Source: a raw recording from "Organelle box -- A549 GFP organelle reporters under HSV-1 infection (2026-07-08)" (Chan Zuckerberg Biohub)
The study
Live A549 human lung adenocarcinoma cells, each well carrying one GFP-tagged organelle marker, were left uninfected or infected with mCherry-tagged herpes simplex virus 1 at MOI 3 and imaged on a spinning-disk confocal every 3 h.

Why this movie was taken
It is one of 18 uninfected control fields (wells A1, D1) for the SEC61B marker, to compare with 32 infected fields (wells B1, C1). It was not chosen for what it shows. Four panels show one field: top left, GFP-SEC61B (endoplasmic reticulum), a maximum projection that may not span the cells' whole depth; top right, label-free phase, one plane; bottom left, the virus's mCherry channel, one plane; bottom right, Hoechst (DNA), one plane. There are 7 frames, at 0, 3, 6, 9, 12, 15 and 18 h after virus was added to the infected wells; 0.351 µm per pixel. Cells can move, divide or detach unseen between frames. Fluorescence is reduced in size, with gamma 0.7 and fixed contrast; the brightest parts can saturate. Bleaching, drift and focus are uncorrected.

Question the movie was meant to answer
Without virus, what happens over 18 h to the cells' number, shape, ER signal and nuclei, and what does the mCherry channel show?

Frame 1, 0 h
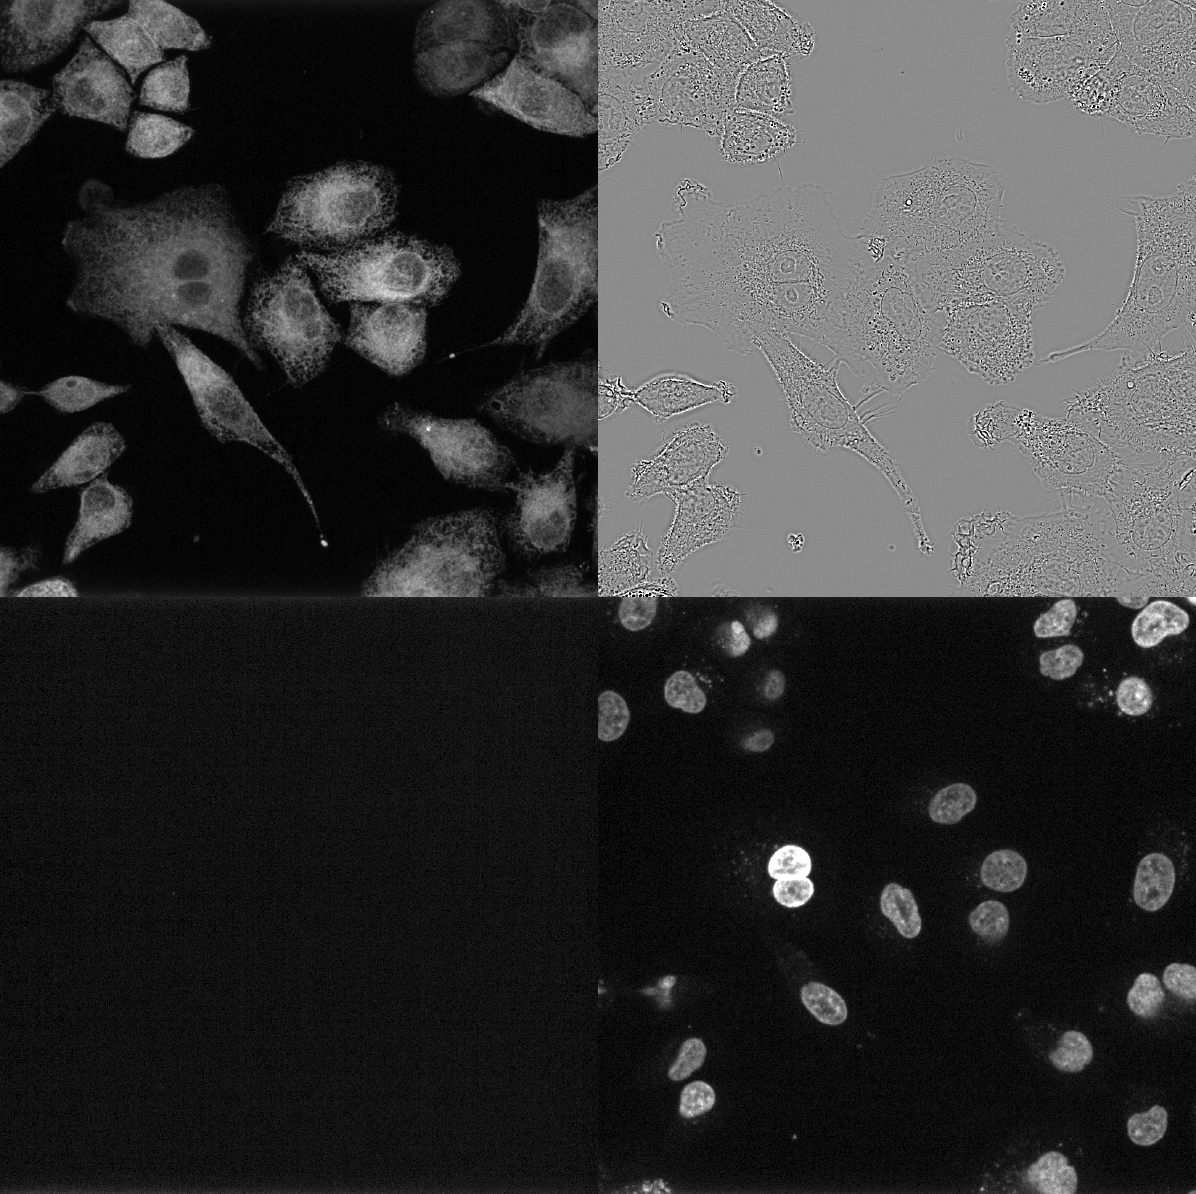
These A549 lung carcinoma cells are spread, attached and mostly interphase-like, giving the uninfected baseline against which HSV-1 damage will be judged. GFP-SEC61B, a tail-anchored subunit of the Sec61 translocon that passes new secretory and membrane proteins into the ER, marks an ER network that is dense around the nucleus and opens into a lacy mesh toward the cell edge. The ER is continuous with the outer nuclear membrane, so a rim outlines several nuclei. Round gaps in the mesh are probably vesicles or lipid droplets that displace ER.

The cells sit in loose islands, with ER-labelled cells covering a little under half of the field, leaving room to migrate and divide. One spindle-shaped cell draws out a long, thin tail, suggesting a migratory, polarised state. A very broad, flat cell holds two tightly apposed, Hoechst-bright nuclei, probably from failed cytokinesis; its ER signal is dimmer, perhaps because it is spread thin or expresses less marker. At the left edge, two small spindle cells remain joined by a thin SEC61B-containing bridge about 10 µm long. Hoechst signal tapers into it and continues faintly across, so they are probably sisters held by trapped chromatin. Most other nuclei are smooth ovals with textured chromatin and no obvious mitotic figures; blurred ones probably lie outside the single Hoechst plane.

In other work, HSV-1 replication compartments push chromatin to the nuclear edge (PMC5473834) and infected cells round up. Here the mCherry channel shows only background, as expected without virus.

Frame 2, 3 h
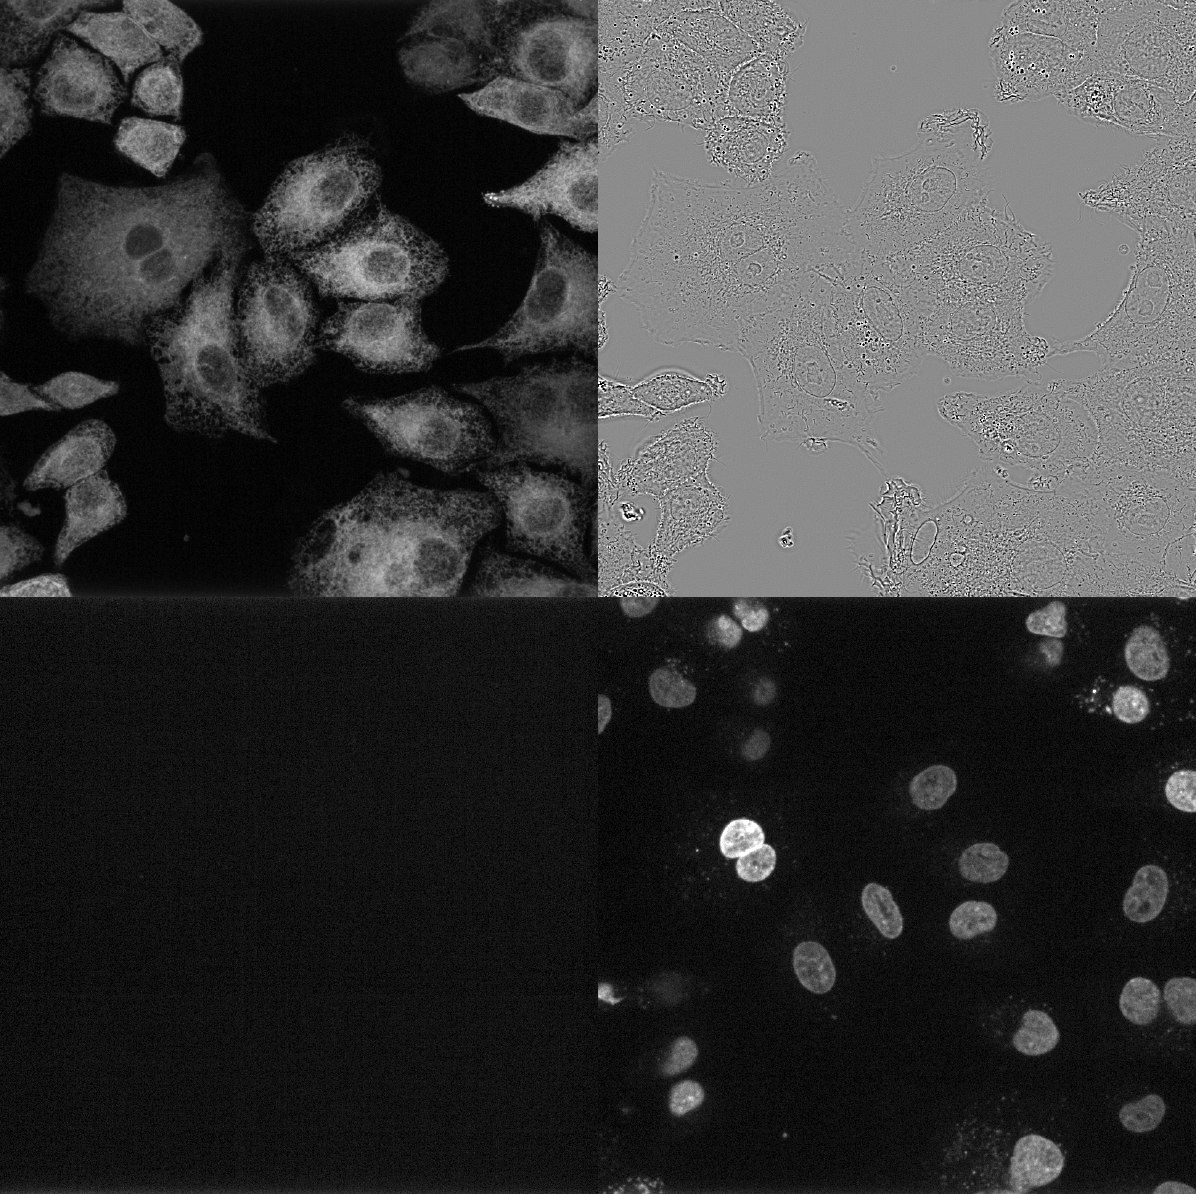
The uninfected cells are remodelling and moving while staying healthy. The spindle-shaped cell has pulled in most of its long tail and broadened against its neighbours, and its nucleus has shifted away from the tail. This supports the idea of a trailing tail, probably released by adhesion disassembly and actomyosin contraction. Its ER followed the new shape, filling the broadened body with a lacy mesh.

The binucleate cell has moved away from the central island's nuclei, and its paired nuclei have turned but remain together. Ruffled margins on the upper island cell and the large lower cell suggest active lamellipodia; these extend beyond the SEC61B-labelled ER, as thin actin-rich edges often do. The lower cell's ruffled front has advanced about 25 µm into open substrate, and its ER has followed. Just behind the ruffle lies an oval void in the ER mesh, about 9 by 15 µm, matched by a sharp outline in phase and lacking Hoechst. It is probably a vacuole, perhaps an unusually large macropinosome, since closing ruffles can form large vacuoles (PMC9630563).

The two small cells bridged at 0 h now touch, although their nuclei are too far out of focus to follow the chromatin between them. A cell entering at the right adds a nucleus by migration. No mitosis is evident, other chromatin stays interphase-like, and mCherry remains at background.

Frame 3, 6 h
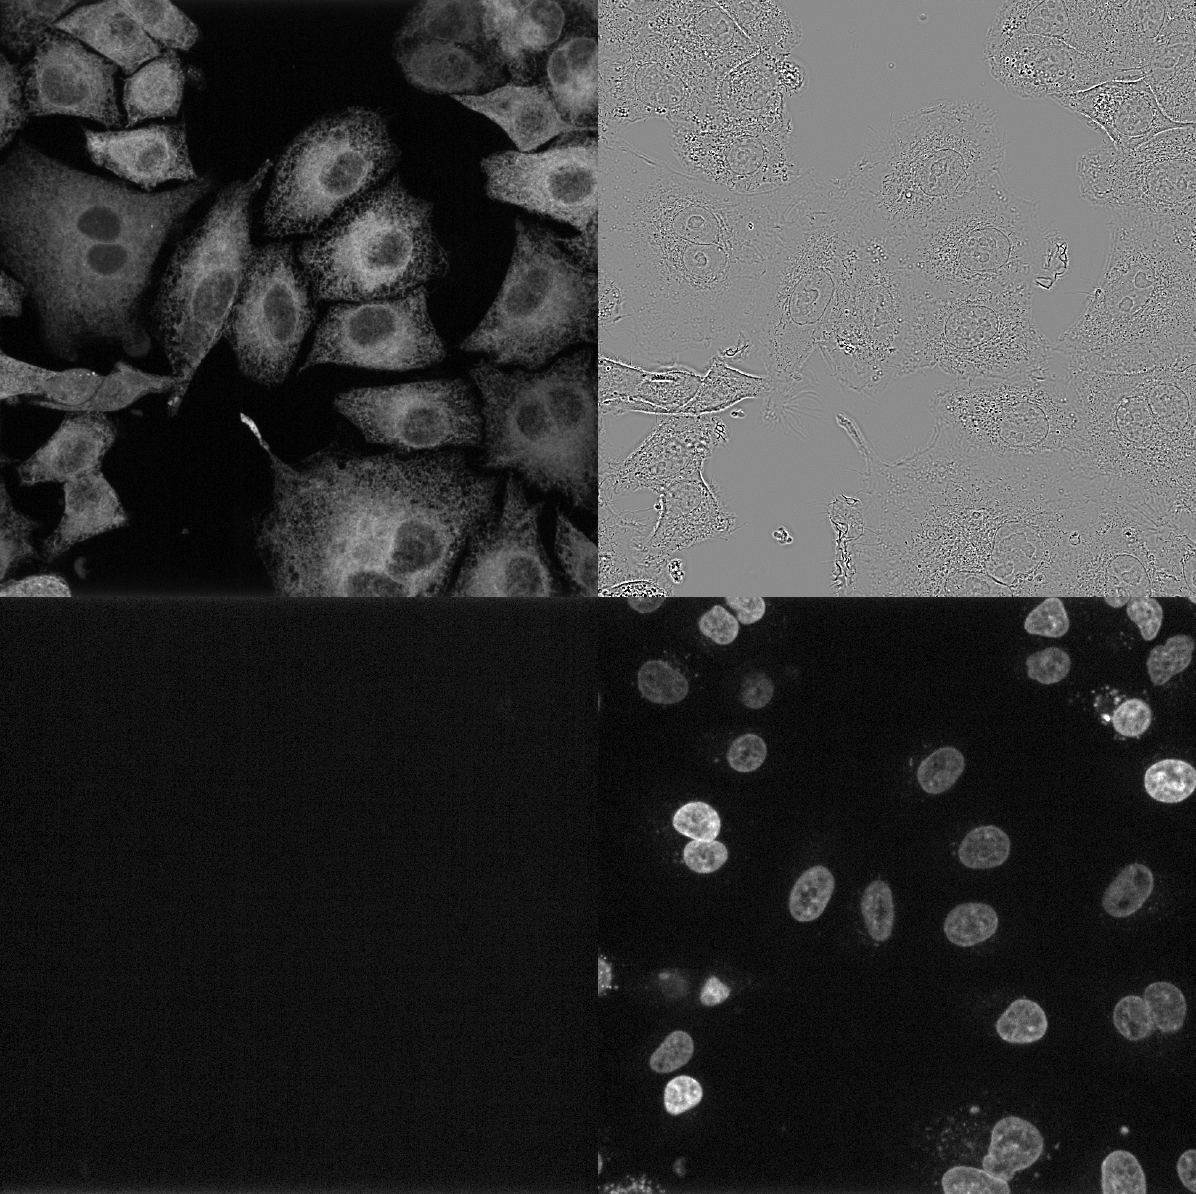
The uninfected cells keep migrating, and their polarity proves changeable. The formerly tailed cell has become a narrow spindle again, its nucleus shifted up between the binucleate cell and its island neighbour, so its broadening by 3 h was temporary. Phase shows fine fibres fanning from its lower end, probably retraction fibres left where adhesions held as the rear contracted. The binucleate cell continues away from the island with its nuclei still paired.

The large lower cell is still advancing: its ruffled margin remains at the front, now roughly 15 µm farther into the gap, with the ER mesh just behind. A thin tail extends from its upper side, with bright SEC61B at the tip, probably ER crowded into a narrow, thick process rather than new ER synthesis. Its oval void is no longer visible, so the presumed vacuole may have emptied, fused or moved out of view. A second nucleus now abuts its first, suggesting that it too may be multinucleate.

The small left-hand cells, probably the pair bridged at 0 h, now press together along a broad contact. One has a small, bright, angular nucleus that could be compressed, stretched or condensing. ER meshes remain intact and other chromatin mostly textured. No mitosis is evident, and mCherry stays at background.

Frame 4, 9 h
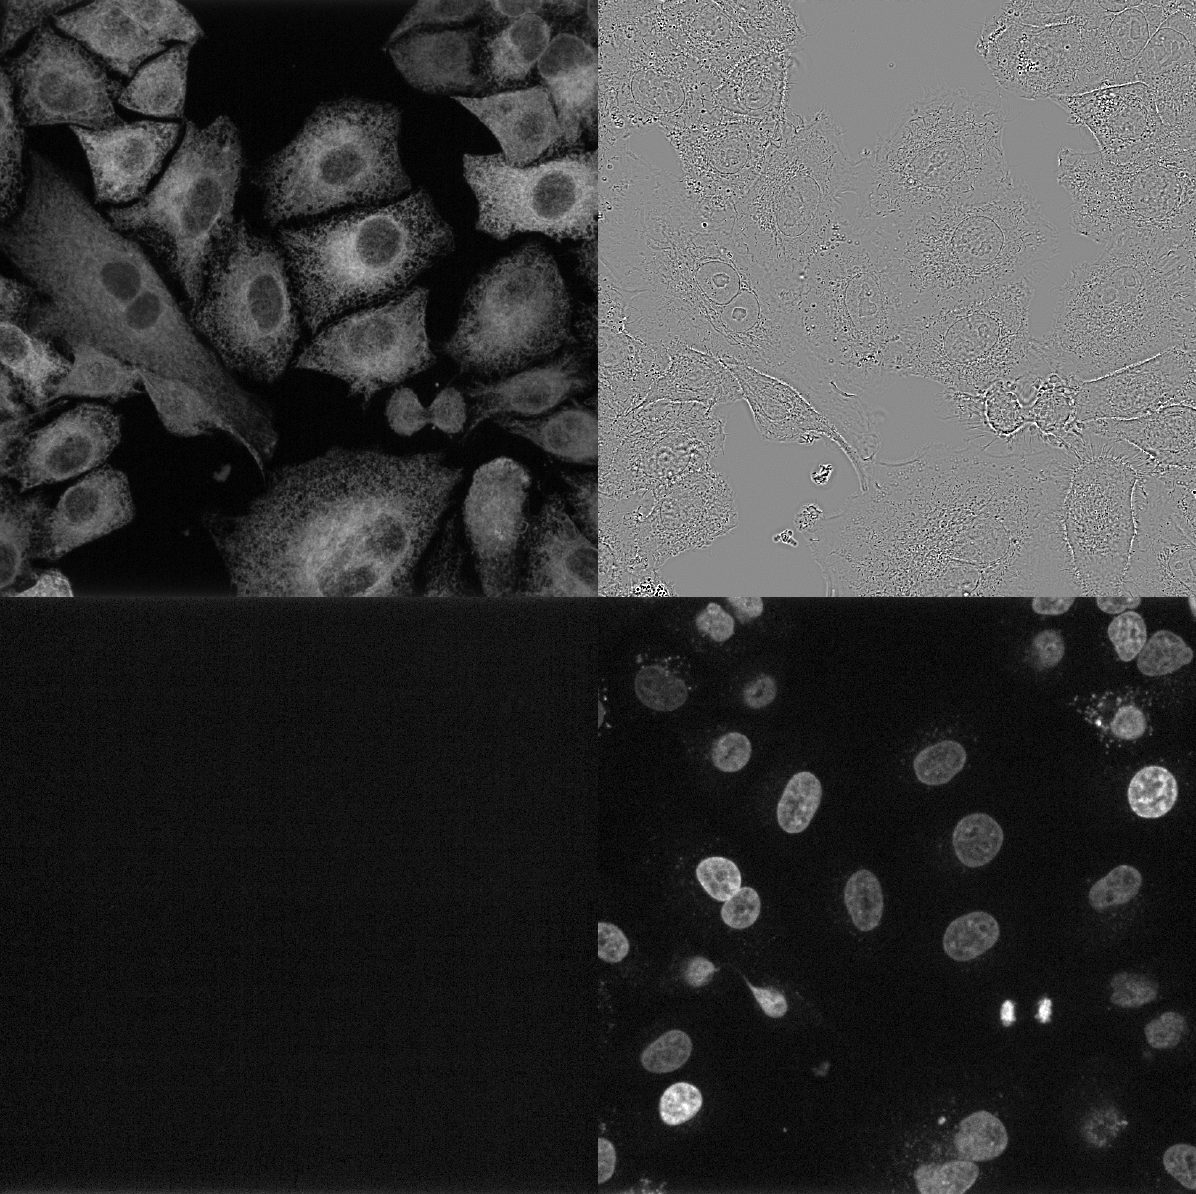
The uninfected population is now dividing: one cell between the central island and the large lower cell has reached late anaphase or telophase. It is probably the flat cell that lay there at 6 h. Two compact, Hoechst-bright chromatin bars have separated by about 13 µm, and the body is pinched at its middle, presumably by the actomyosin ring. SEC61B fills both lobes and the narrow bridge, so each daughter inherits ER. Phase-visible fibres still tether the rounded cell to the substrate. Just below, another cell has narrowed and thickened, with a blurred nucleus, perhaps rounding for mitosis or simply contracting.

In the left-hand pair, the angular nucleus flagged at 6 h is now a teardrop, and a thin Hoechst strand runs from it across a gap of about 12 µm to a small point on its neighbour's nucleus. The two bodies meet at a narrow, SEC61B-containing neck along the same path. This is probably a chromatin bridge from faulty segregation, pulled taut as the cells move; it matches the bridged pair at 0 h, if these are the same cells, and argues against death.

The binucleate cell has elongated and moved back toward the island, while the former spindle cell has moved up past it and broadened. The large cell's ER-bright tail is gone, probably retracted or shed. mCherry remains at background.

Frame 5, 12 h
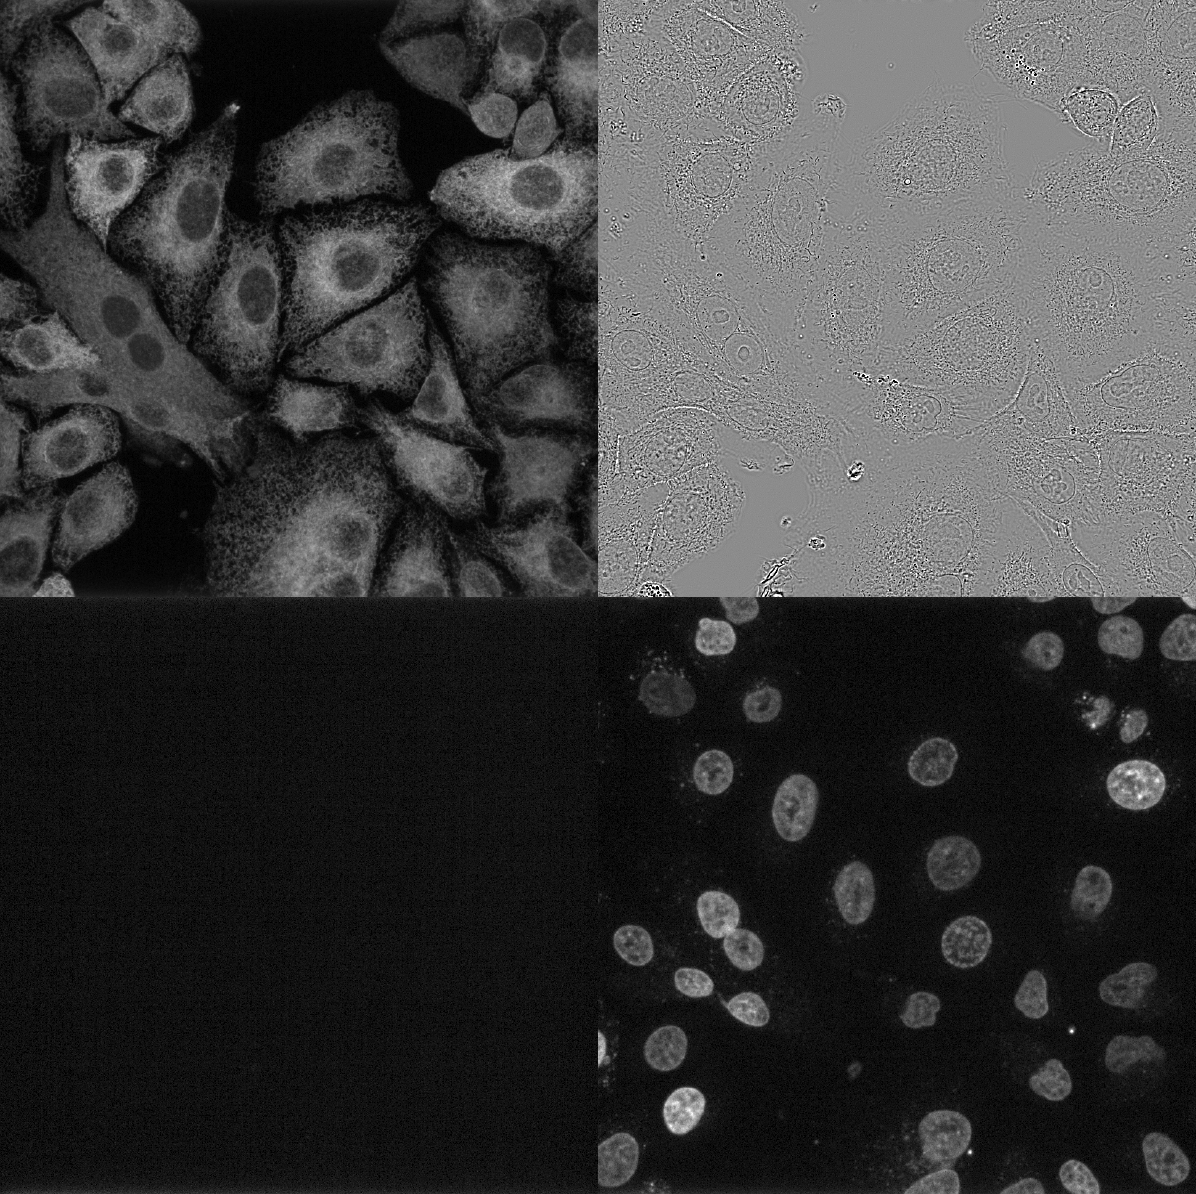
The uninfected culture is still proliferating and filling its gaps. At upper right, one cell with scattered Hoechst puncta has been replaced by two small, rounded, touching cells, each with its own nucleus and most puncta beside one of them. They are probably fresh daughters that have not yet respread, so a whole mitosis passed between frames.

The telophase cell has finished dividing: small cells with decondensed nuclei now occupy its site, two of them probably its daughters, with SEC61B around their nuclei. The narrowed cell below is gone; it may have moved up to become the third small cell or divided unseen. These cells and their spreading neighbours have largely closed the gap between the central island and the large lower cell. One central-island nucleus has become round and coarsely speckled, possibly early chromosome condensation.

In the left-hand pair, the teardrop nucleus has rounded, keeping a short point, as the two nuclei drew closer. No narrow neck or clear ER boundary now separates them. This favours a chromatin bridge that has shortened or broken over apoptosis, and the two bodies may be merging as the cleavage furrow regresses, a known outcome of unresolved bridges (PMC8699595).

ER meshes stay intact, and mCherry remains at background.

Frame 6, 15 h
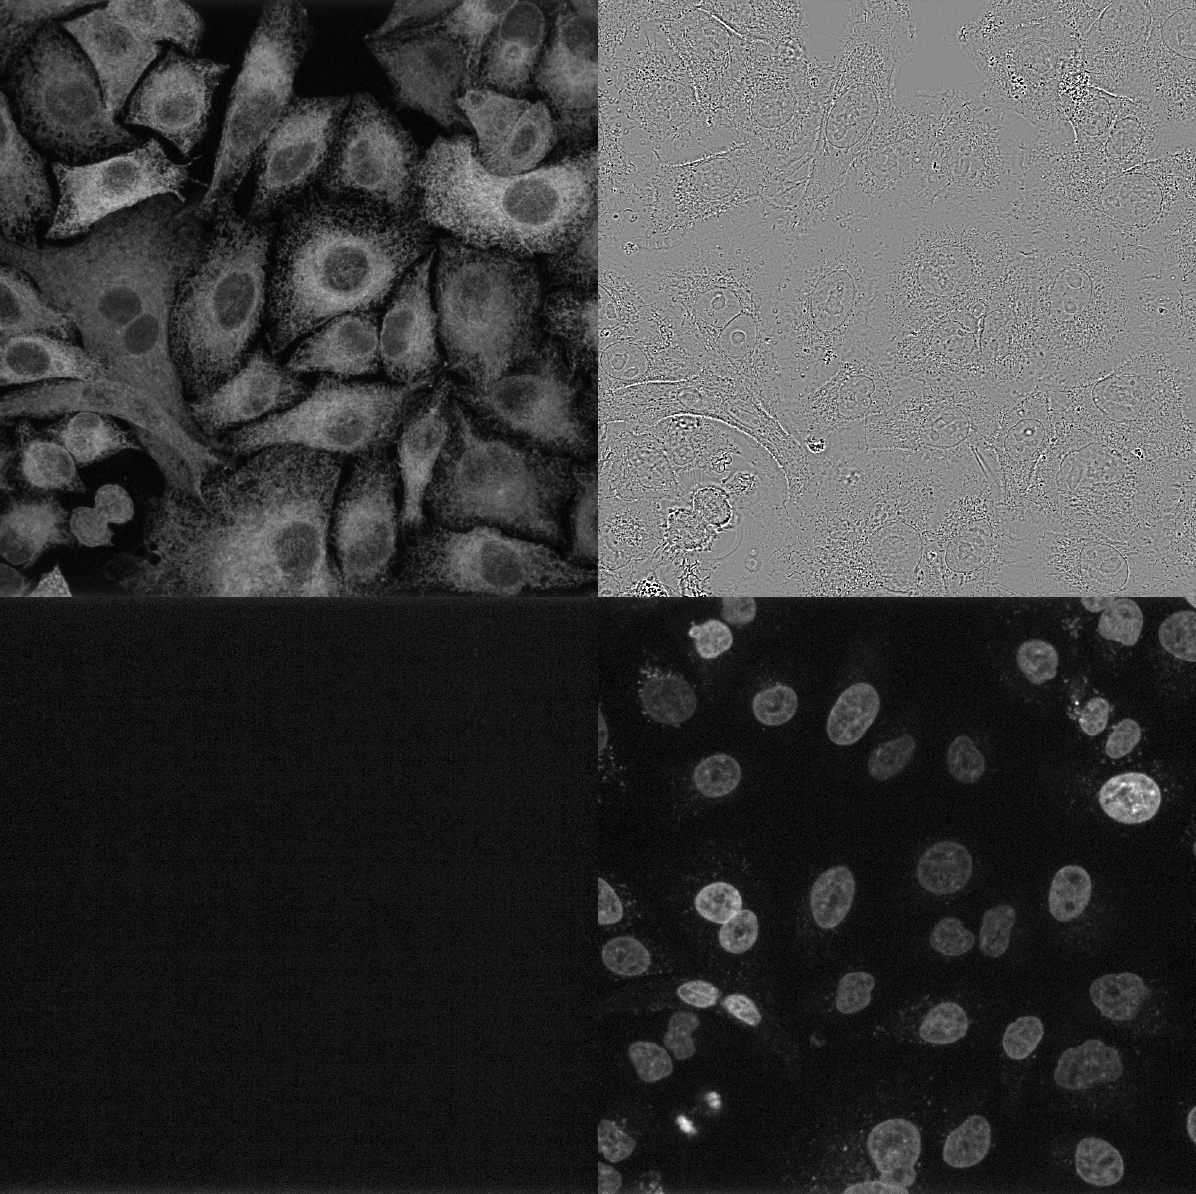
A burst of division now drives the uninfected population's growth. In the lower-left gap, a cell whose nucleus was Hoechst-bright at 12 h is in late anaphase or telophase: its chromatin forms two compact bars and its body two rounded lobes, each filled with SEC61B. Three other single cells have been replaced by paired smaller cells with interphase-like nuclei, one just above this cell, one in the central island and one at its upper edge. They probably completed mitosis unseen and are respreading. The central cell's speckled chromatin at 12 h was therefore probably early condensation. The upper-right daughters have flattened but still touch.

Migration also fills space: the formerly tailed cell has again become a spindle and moved upward into the gap, its nucleus shifting about 45 µm since 12 h.

Both nuclei of the left-hand pair now lie in one dim, arched ER territory, tapered toward each other but without a clear strand between them. The pair has probably become one binucleate cell through failed cytokinesis, although a membrane boundary too fine for the ER marker cannot be excluded. Its smooth concave edge suggests contractile tension that could be deforming the nuclei. ER meshes remain intact, and mCherry stays at background.

